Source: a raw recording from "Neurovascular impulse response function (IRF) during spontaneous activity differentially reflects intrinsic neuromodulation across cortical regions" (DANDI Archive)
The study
The authors image the dorsal cortex of awake, head-fixed mice by wide-field microscopy during spontaneous activity, and ask whether the coupling between neuronal activity and blood vessels depends on neuromodulators (norepinephrine or acetylcholine) and arousal, and differs across regions.

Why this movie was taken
It is one of many such recordings, not chosen for what it shows, and may be uneventful. Female Thy1-jRGECO1a mouse with a GRAB-ACh sensor; no stimulus. One of two imaged hemispheres, front up, midline at left. Four simultaneous panels of the same field, left to right: neuronal calcium (-7.2 to +8.2% dF/F), acetylcholine (-4.7 to +6.6% dF/F), total hemoglobin (blood volume; -6.6 to +8.5 uM), deoxyhemoglobin (-11.2 to +3.5 uM). Brighter means more. 188 frames, 0 to 37.4 s, about 0.2 s apart (two 10 Hz frames averaged), cut from a longer run; lightly smoothed, masked outside the brain. Single cells are not resolved; scale unknown; no motion or bleaching correction was added. Vessel outlines or dimming in panels 1-2 can be artefacts. Recorded separately: pupil diameter rises from 0.38 to 0.82 of eye diameter (run median 0.40); whisking is 0.16-0.33 (run median 0.14).

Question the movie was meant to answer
How do calcium, acetylcholine and the two hemoglobin signals vary over time and across the cortex, and how do they relate to each other and to arousal?

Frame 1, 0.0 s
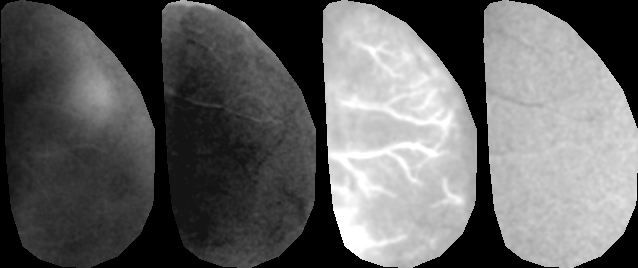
The system is the awake mouse's dorsal cortex and its blood supply. Thy1-driven jRGECO1a reports calcium, mainly in excitatory neurons and their neuropil, pooled over many cells. GRAB-ACh reports extracellular acetylcholine, released largely by basal forebrain axons. In other work, active neurons and astrocytes relax arteriolar smooth muscle, so inflowing blood raises total hemoglobin and, when oxygen supply outpaces use, washes out deoxyhemoglobin, usually a second or so after the activity. Acetylcholine and norepinephrine rise with arousal and can reshape firing and vessel tone; norepinephrine can constrict vessels. The recording asks whether that coupling holds across regions as arousal changes.

The cortex starts in a low-cholinergic state: acetylcholine is low, especially in medial and posterior cortex, fitting the small pupil reported at the start. Calcium is also about 4% below its mean over most of the hemisphere, apart from one active anterolateral patch, probably sensorimotor cortex. Yet blood volume is high everywhere and strongest along branching surface vessels that run to the midline. Large midline pial veins drain to the sagittal sinus (PMC11931294), so these are probably veins, swollen with well-oxygenated blood because deoxyhemoglobin is uniform and near baseline. Vascular volume therefore does not match present activity. In other mice blood volume rises strongly in sleep (PMC7758068), so low arousal may explain it; earlier activity or a slow oscillation in tone could too, and one frame cannot separate them.

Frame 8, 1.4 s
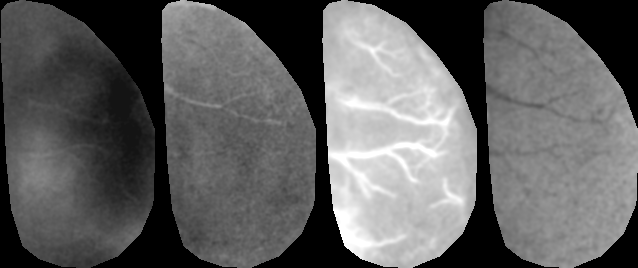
Activity travels across the cortex rather than staying in one area. Within 0.2 s the anterolateral calcium patch gives way to activity along the lateral edge. A posterolateral patch persists until about 1.0 s. Lateral neurons then fall quiet, first anteriorly and then along most of the lateral cortex, while calcium rises in medial posterior cortex, probably retrosplenial or medial visual areas. Such shifting active and silent zones resemble the slow waves known from low-arousal cortex.

The acetylcholine signal rises across the hemisphere, mostly in a step between 0.6 and 0.8 s that coincides with a brief hemisphere-wide calcium rise, erasing its medial-posterior deficit and bringing it near its mean. That step may reflect basal forebrain release. Much of the slower rise may be optical, because the sensor's vessel lines brighten as deoxyhemoglobin falls, and a fall this size could account for most of the change.

Blood volume stays high, but deoxyhemoglobin falls by nearly 4 uM everywhere, most along the midline-draining veins. Fresh blood is outpacing oxygen use, probably a late washout from dilation that began before the clip.

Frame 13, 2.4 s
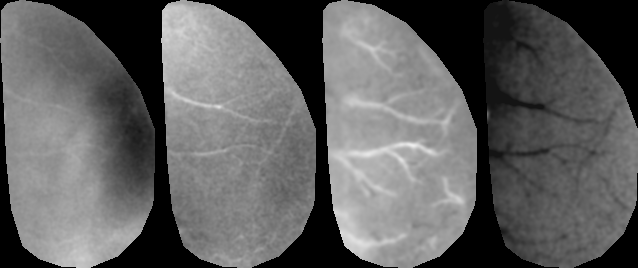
The cortex probably begins an arousal transition here. Until 2.2 s, lateral neurons stay deeply silent, probably in somatosensory areas, while medial-posterior neurons stay moderately active. Within the next 0.2 s, calcium rises across medial, posterior and frontal cortex together and lateral silence partly lifts. That is broader and more synchronous than the earlier shifting patches.

The acetylcholine signal pauses from about 1.6 to 2.0 s, then rises with the activation, most in frontal-medial cortex. It therefore does not clearly lead the calcium, and falling deoxyhemoglobin, which also brightens vessel lines in this sensor, could produce much of the rise so far. A shared arousal input is as likely as cholinergic drive.

Blood volume drifts down, then drops sharply at 2.4 s, as deoxyhemoglobin falls further, especially near the frontal midline and along veins. Oxygenated hemoglobin stays at its highest, so the blood lost is mainly deoxygenated, as if veins are emptying while supply is still generous. Arousal-linked norepinephrine could constrict vessels, but a step in 0.2 s is fast for vascular muscle, and the tissue shifts slightly at this moment, so movement probably contributes. The new activity is too recent to have produced dilation.

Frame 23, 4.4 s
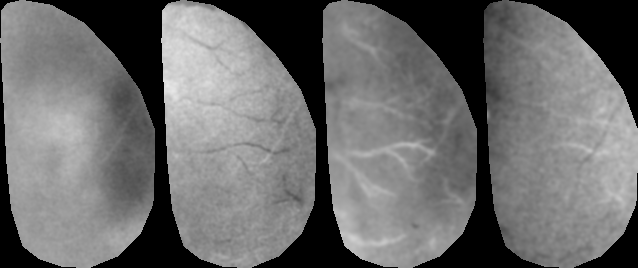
The cortex holds its broad activation while blood moves from washout to reduced fresh inflow. Medial and central calcium jumps further by 2.6 s, peaks again at 3.4–3.6 s, dips by 4.2 s, then partly returns centrally as lateral silence becomes shallower. This is fluctuating activity, but well above the opening level, and the pupil begins to widen over these seconds, so arousal is now rising.

The acetylcholine signal climbs steeply with the activation and peaks frontomedially at 2.8 s. Deoxyhemoglobin changes far too little between 2.4 and 2.8 s to produce that jump, so basal forebrain release is likely, though its frontomedial peak lies where deoxyhemoglobin is lowest. The later decline is less certain: vessel lines in the sensor reverse as deoxyhemoglobin recovers, which could explain it entirely.

From about 2.8 s, deoxyhemoglobin recovers everywhere, highest laterally, while total hemoglobin falls most in anterior and lateral cortex and its vessels fade. Oxygenated blood roughly halves its excess, probably because arterioles are constricting or returning to resting tone. The lateral volume deficit relative to medial cortex deepens until about 4 s, seconds after lateral neurons fell silent, as delayed neurovascular coupling predicts; arousal-linked constriction could add a global fall.

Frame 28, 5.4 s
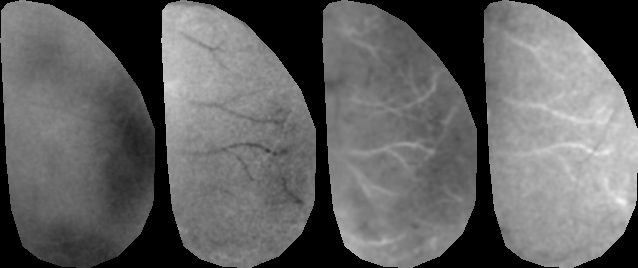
The broad activation lapses into renewed lateral silence, although arousal itself is still climbing: the pupil keeps widening through these seconds. Central neurons lose their activity by 4.6–4.8 s, and a posterolateral patch stays active until about 4.8 s. Lateral silence partly lifts at 5.0 s, then by 5.4 s returns deeper than at 4.4 s, though not as deep as near 2 s, as posterior neurons also fall quiet and medial calcium sinks. These switches within 0.2 s are faster than the blood changes, so they are probably neuronal, perhaps synchronized silent periods carried over from the low-arousal state.

The acetylcholine signal declines across the hemisphere but remains highest frontomedially. Rising deoxyhemoglobin, which darkens vessel lines in the sensor, could account for nearly all of this decline, so release may not be waning.

Deoxyhemoglobin rises everywhere while total hemoglobin falls only slightly, so oxygenated blood is still falling. With calcium low, reduced inflow explains this better than greater oxygen use. Transverse vessels fill with deoxyhemoglobin, as midline-draining veins should; one oblique lateral vessel stays volume-rich but deoxyhemoglobin-poor, suggesting an artery.

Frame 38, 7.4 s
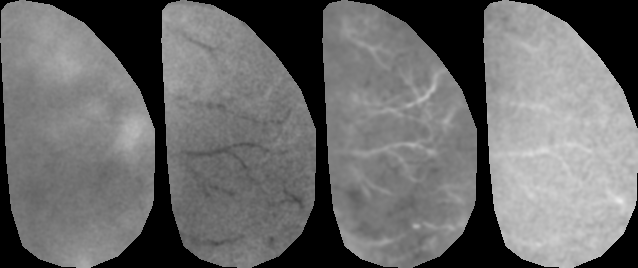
The lateral cortex rebounds from its silent period. Silence has largely lifted by 5.8 s. Within another 0.2 s, posterolateral neurons fire together, while an anterolateral zone stays quieter. Activity then shrinks to the lateral edge, returns with a frontal patch at 6.8 s, fades, and reappears frontally and more anteriorly in lateral cortex at 7.4 s. Such local, alternating bursts after silence differ from the broad activation at 2.4–3.6 s, even though the pupil keeps widening.

The acetylcholine signal drifts down a little, and its frontomedial excess shrinks. Deoxyhemoglobin is still rising for much of this time and could account for the drift, so cholinergic tone may be roughly steady. Neurons rebound without a clear acetylcholine rise.

Blood volume grows along the anterolateral artery-like vessel and a posterolateral branch, with little matching deoxyhemoglobin, suggesting arterial dilation. The lateral cortex also regains the blood volume it had lost relative to medial cortex, about a second behind its neuronal rebound, which suits local coupling, though cause is unproven. Posterior-medial volume falls. Vein-like vessels lose deoxyhemoglobin contrast by 7.4 s while surrounding tissue stays high, so any washout is only beginning.

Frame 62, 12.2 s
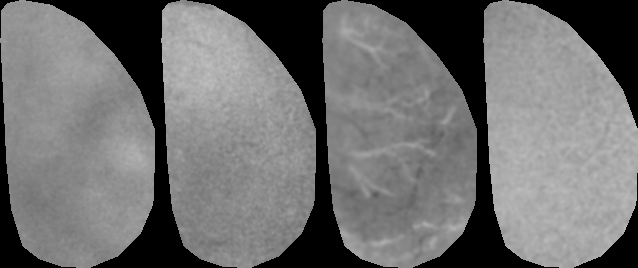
The cortex runs another burst-and-silence cycle, then enters a broader activation with renewed cholinergic tone. Lateral neurons are widely active at 8.2 s but deeply silent by 9.0 s, when posterior calcium also drops. This silence largely lifts by 9.8 s, small lateral patches follow, and medial and posterior neurons are active together at 11.2–11.4 s while lateral cortex lags. By 12.2 s this fades to one lateral patch, so it too is transient.

Acetylcholine steps up at 11.2 s together with the medial activation and stays highest frontally, resembling the episode near 2.4 s. Falling deoxyhemoglobin inflates part of the rise, as bright vessel lines at 11.4 s show. The frontal excess outlasts those lines, so real release is likely.

Blood volume rises briefly at 7.6–7.8 s while deoxyhemoglobin dips, a short hyperemia that precedes the 8.2 s burst and so probably follows the earlier lateral and frontal activity. Deoxyhemoglobin rebounds by 9.4 s, then falls everywhere to about 11.2 s with only a slight rise in total hemoglobin. Faster flow, possibly after the lateral activity, could explain this, though its global spread suggests a shared drive. The anterolateral artery's dilation reverses by 9.0 s, so that widening was short-lived.

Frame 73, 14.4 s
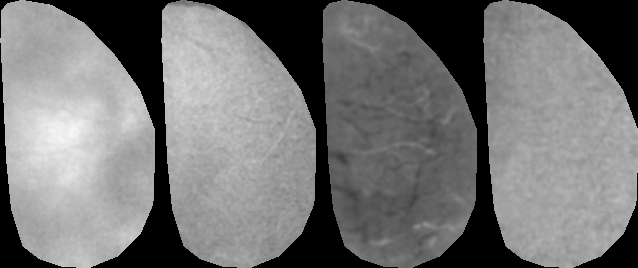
The cortex moves towards a more cholinergic, more active state, while its vessels lose blood. Acetylcholine, at first concentrated frontally, dips near 12.8 s and then rises across the hemisphere from 13.0 s, reaching posterior cortex too. This probably reflects wider basal forebrain release, because deoxyhemoglobin, the main hemodynamic contaminant of this signal here, barely changes.

Neurons still switch in brief episodes. The lateral patch shifts anteriorly at 12.6 s, activity broadens across the hemisphere at 13.0 s, then subsides. By 14.4 s, central-medial neurons fire in the strongest burst so far, probably in limb-trunk sensorimotor and parietal cortex, while posterolateral cortex stays quieter. Its onset within 0.2 s is too fast for a blood artefact, and whisking reaches its highest level of the recording in this second and a half, so movement probably accompanies it.

Total hemoglobin falls everywhere by nearly 2 uM between 12.2 and 13.2 s, then stays low, and artery-like vessels fade. Deoxyhemoglobin changes little, so mainly oxygenated blood is lost. A global decline over about a second, without a comparable loss of calcium, fits arousal-linked constriction, perhaps noradrenergic, better than local coupling. The new burst is too recent to have dilated vessels.

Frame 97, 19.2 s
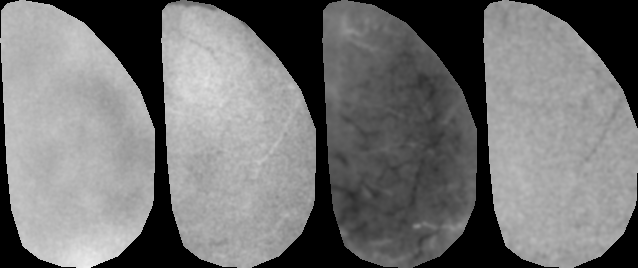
Cholinergic tone fluctuates rather than settling. The central-medial burst is gone by 15.2 s, leaving lateral activity and posterior quiet. Smaller episodes follow: posterolateral at 16.0 s, frontal at 16.8 s, anterolateral at 17.6 s. By 19.2 s medial and posterior neurons are again broadly active, strongest at the posterior edge, probably visual cortex.

Acetylcholine wanes to a low at 16.8 s, rebounds by 17.4 s, dips and rises again at 19.0–19.4 s, in all regions to a similar degree. The first rebound comes while deoxyhemoglobin is rising, which should darken the sensor, so renewed release is likely.

Blood volume recovers slightly at 15.0–16.0 s. The recovery is widespread, but the territory of the central-medial burst gains about 0.5 uM more than the rest from about a second after it, as local neurovascular coupling predicts. Volume then falls further, most laterally and posteriorly, recovers partly at 18.0 s and falls again, probably through continuing arousal-linked constriction as the pupil widens. Deoxyhemoglobin fills vein-like vessels and tissue at 17.2–18.0 s, consistent with slower inflow and continued oxygen extraction, then clears by 19.0–19.2 s as volume reaches its lowest so far.

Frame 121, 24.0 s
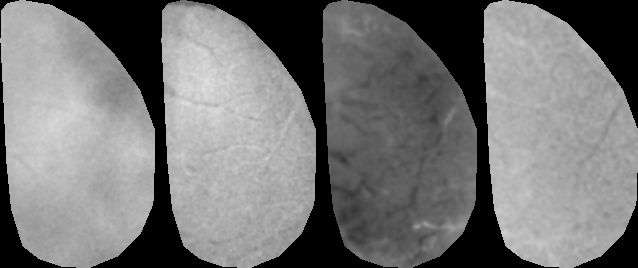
The cortex runs low on fresh blood, then inflow returns. Deoxyhemoglobin climbs from 19.4 s and peaks at 22.8–23.2 s in tissue and in transverse vessels running to the midline. These vessels lose total volume at 21.6–22.4 s while deoxyhemoglobin stays high, so they are probably veins carrying less, more desaturated blood. Continued constriction would produce this. By 24.0 s deoxyhemoglobin has cleared everywhere, volume has partly recovered, and the oblique lateral artery has refilled.

Neurons move from lateral activity at 20.0 s to a strong central-medial burst at 21.6–22.0 s, much like that at 14.4 s. Lateral, then central activity follows, with anterolateral silence by 24.0 s. About a second after the burst its territory gains roughly 0.5 uM of blood relative to the rest, so local vasodilation is present. The later washout is far broader and suggests a shared drive.

Frontal and central-medial acetylcholine peaks with the burst although deoxyhemoglobin is higher than at 20.0 s, so release is likely. Its dip at 23.2 s and later recovery mirror deoxyhemoglobin and are less certain.

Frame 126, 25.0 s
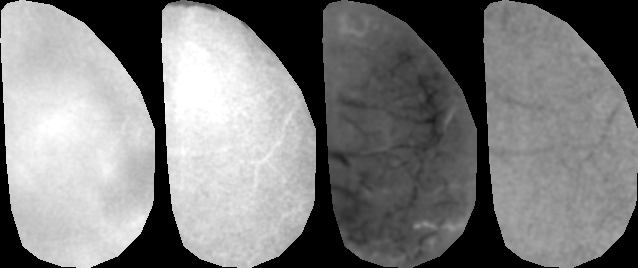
The cortex enters its strongest coordinated activation so far, and the acetylcholine signal jumps with its peak. Anterolateral silence eases by 24.2 s, and an oblique band of lateral neurons becomes active at 24.4–24.6 s. By 24.8 s the central-medial cortex fires too, and by 25.0 s calcium is high almost everywhere except a quieter posterolateral zone.

Acetylcholine climbs unevenly to 24.8 s, then steps up by about 1.7% across the hemisphere within 0.2 s, most in frontomedial and central-medial cortex. Hemoglobin changes too little in that step to explain it, so basal forebrain release is likely to contribute. A step this uniform in a single sample could also include movement or noise, and whisking gives no sign of an abrupt bout. Because calcium rose first, this acetylcholine did not start the burst; a shared arousal input may drive both.

Deoxyhemoglobin keeps falling, now most clearly in the transverse veins, which also lose total volume. Oxygenated inflow from the earlier recovery may be clearing them, but they are also emptying, and tissue volume stays low. The new activity is too recent for a vascular response.

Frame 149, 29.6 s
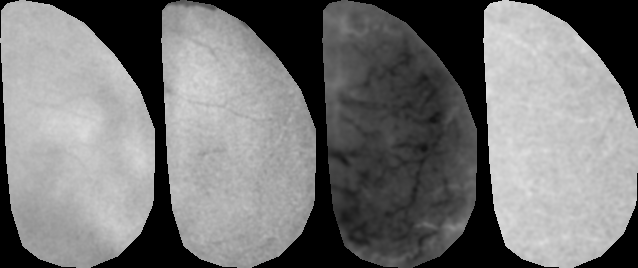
The cortex fires its strongest burst yet, but its blood supply shrinks overall instead of expanding. Calcium eases by 25.6–25.8 s, peaks across central-medial and posterior-medial cortex at 26.6–26.8 s, then contracts to a central patch at 27.2 s. By 28.0 s posterior neurons are quiet, and weaker lateral, posterolateral and central activity follows, strongest laterally at 29.2 s.

The acetylcholine jump at 25.0 s falls straight back within 0.2 s, so that peak was brief. Acetylcholine then stays high and peaks again with the burst at 26.6–27.0 s, strongest in frontomedial and central-medial cortex. Because deoxyhemoglobin is rising then, release is likely. It wanes from 27.2 s, when dark vein lines mark hemodynamic contamination.

Deoxyhemoglobin climbs to about 27.2 s, then stays near that level and edges up by 29.6 s. The transverse veins lose volume yet gain deoxyhemoglobin, most sharply at 27.2 s, so they probably carry less, more desaturated blood. Volume recovers by about 1 uM by 28.0 s, only slightly more over the burst territory, so local hyperemia is weak beside the global loss. Constriction, perhaps noradrenergic, probably outweighs dilation while neurons keep using oxygen. Movement could contribute to the abrupt venous change. The clearance at 25.0 s therefore did not last.

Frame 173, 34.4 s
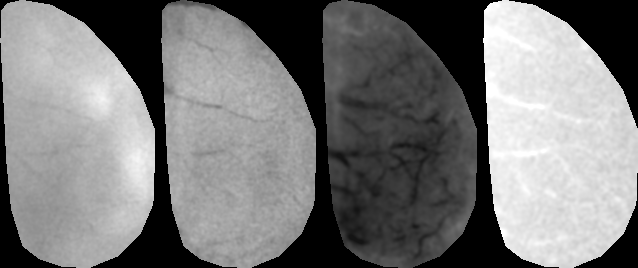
The cortex gets a brief flush of oxygenated blood, then becomes more desaturated than at any earlier point shown. Deoxyhemoglobin falls from about 30.0 to 31.0 s, and total volume rises by about half a micromolar at 30.6 s before falling again. This comes four seconds after the 26.6 s burst, late for neurovascular coupling, and little more than a second after lateral activity at 29.2 s, which fits better; its wide spread again suggests a shared drive.

From about 31.4 s deoxyhemoglobin climbs, while total volume drops to its lowest so far at 32.0 s. By 32.8 s the transverse veins have filled with deoxyhemoglobin while their volume stays low. Total volume recovers only slightly, and the lateral and posterolateral artery-like branches fade. Inflow is probably throttled by constriction while neurons keep extracting oxygen. Rising deoxyhemoglobin everywhere, despite patchy activity, points to a shared vascular drive.

Neurons still switch locally: lateral silence at 31.2 s gives way to frontal and lateral activity, a strong lateral burst at 32.8 s, and anterolateral and lateral patches at 34.4 s. Acetylcholine rises in all regions to about 32.2 s despite rising deoxyhemoglobin, so release is likely; its later fall, with dark vein lines, is partly suspect.

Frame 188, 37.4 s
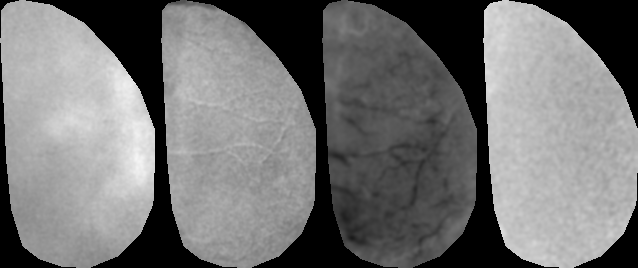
The cortex stays desaturated for about two more seconds, then oxygenated blood returns. The transverse veins lose much of their deoxyhemoglobin contrast by 35.4 s, yet tissue deoxyhemoglobin stays high until 36.6 s, then drops by about 3 uM across the hemisphere over the last 0.8 s. Total volume has crept up by only about 1 uM since 34.4 s and the oblique lateral artery stays volume-poor, so faster upstream inflow is more likely than dilation there. Activity at 34.4–35.0 s came about two seconds before this washout, so delayed hyperemia could contribute, but its global spread favors a shared vascular drive. Movement could sharpen the final step.

Neurons keep switching locally: anterolateral activity at 34.8 s, posterolateral silence at 35.4 s, then separate lateral patches. By 37.4 s the lateral edge and a central patch fire together, too recently to explain the washout.

Acetylcholine rises briefly at 35.0 and 35.4 s, most in central- and posterior-medial cortex, then falls while tissue deoxyhemoglobin stays high. Each rise lasts a single sample, so noise or movement may add to any release. At 37.4 s bright vessel lines mark hemodynamic contamination, not renewed release.

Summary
Cortical neurons use oxygen, arterioles and veins set its supply and removal, and basal forebrain axons release acetylcholine that can tune both firing and vessel tone. The clip follows one rise in arousal. The hemisphere began with low calcium, low acetylcholine, a small pupil and blood-filled vessels (0.0 s). A broad activation at 2.4–2.8 s raised calcium and acetylcholine together, just as the pupil began to widen. Until about 12 s, activity stayed patchy: lateral neurons fell silent (1.4–5.4 s, 9.0 s) and rebounded. Central-medial neurons then fired strong bursts at 14.4, 21.6 and 25.0–26.8 s, while mean calcium climbed by about 8%. Acetylcholine rose unevenly, was high from 25.0 to 27.0 s and waned later. Blood volume fell by about 10 uM, reaching its lowest at 32.0 s, and deoxyhemoglobin, washed out by 2.6 s, climbed to its highest near 34 s. This is consistent with constriction while neurons kept extracting oxygen. In other mice, arterioles dilated in sleep constrict rapidly on waking (PMC7758068); whether this mouse was drowsy at the start is unknown. At 37.4 s deoxyhemoglobin dropped, though only to about its starting level.

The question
The movie answers it partly. Two vascular components add together. The slow one is global and inverse: blood volume falls as calcium, acetylcholine and pupil rise. The fast one is local and positive: once the hemisphere mean is removed, blood volume follows calcium in the same place by about 1 s, and deoxyhemoglobin falls there, early and late in the clip alike. Neurovascular coupling therefore persists, but local gains of about half a micromolar are small beside the global loss. A local component and a global one linked to pupil are also known in visual cortex (PMC4922613). Acetylcholine is broader than calcium and highest in frontal and central-medial cortex. Its fast changes partly mirror deoxyhemoglobin, and jRGECO1a light can leak into this channel (PMC11177117), so small steps are uncertain. Norepinephrine was not imaged, and one drift in one direction cannot establish cause; three other recordings in the set show no such tight inverse link between pupil and volume.

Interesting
1. The same central-medial territory bursts at 14.4, 21.6 and 25.0–26.8 s, each in a period of relatively high whisking. It may be limb-trunk sensorimotor cortex engaged by repeated body movements. I am confident of the recurrence and unsure of the cause. Atlas registration and limb video aligned to the bursts would test it.

2. Lateral neurons stay silent at 4.4 s while frontal acetylcholine is high, and lateral cortex then loses blood relative to medial cortex. Cholinergic tone may not end local silence evenly, or inhibition may dominate laterally. Confidence is good for the silence and its vascular echo, and lower for acetylcholine, given blood contamination. Laminar recordings, with cholinergic axons silenced locally, could test this.

3. The transverse veins turn from volume-rich (0.0 s) to strongly volume-poor (from about 22 s), while their deoxyhemoglobin rises and falls. Veins may passively empty as upstream arterioles constrict; midline draining veins also lose blood early at locomotion onset in other mice (PMC11931294). The reversal is clear and the venous identity well supported, but the mechanism is only probable. Two-photon measurement of arterial and venous diameter and flow, with and without adrenergic blockade, would separate constriction, passive emptying and movement.

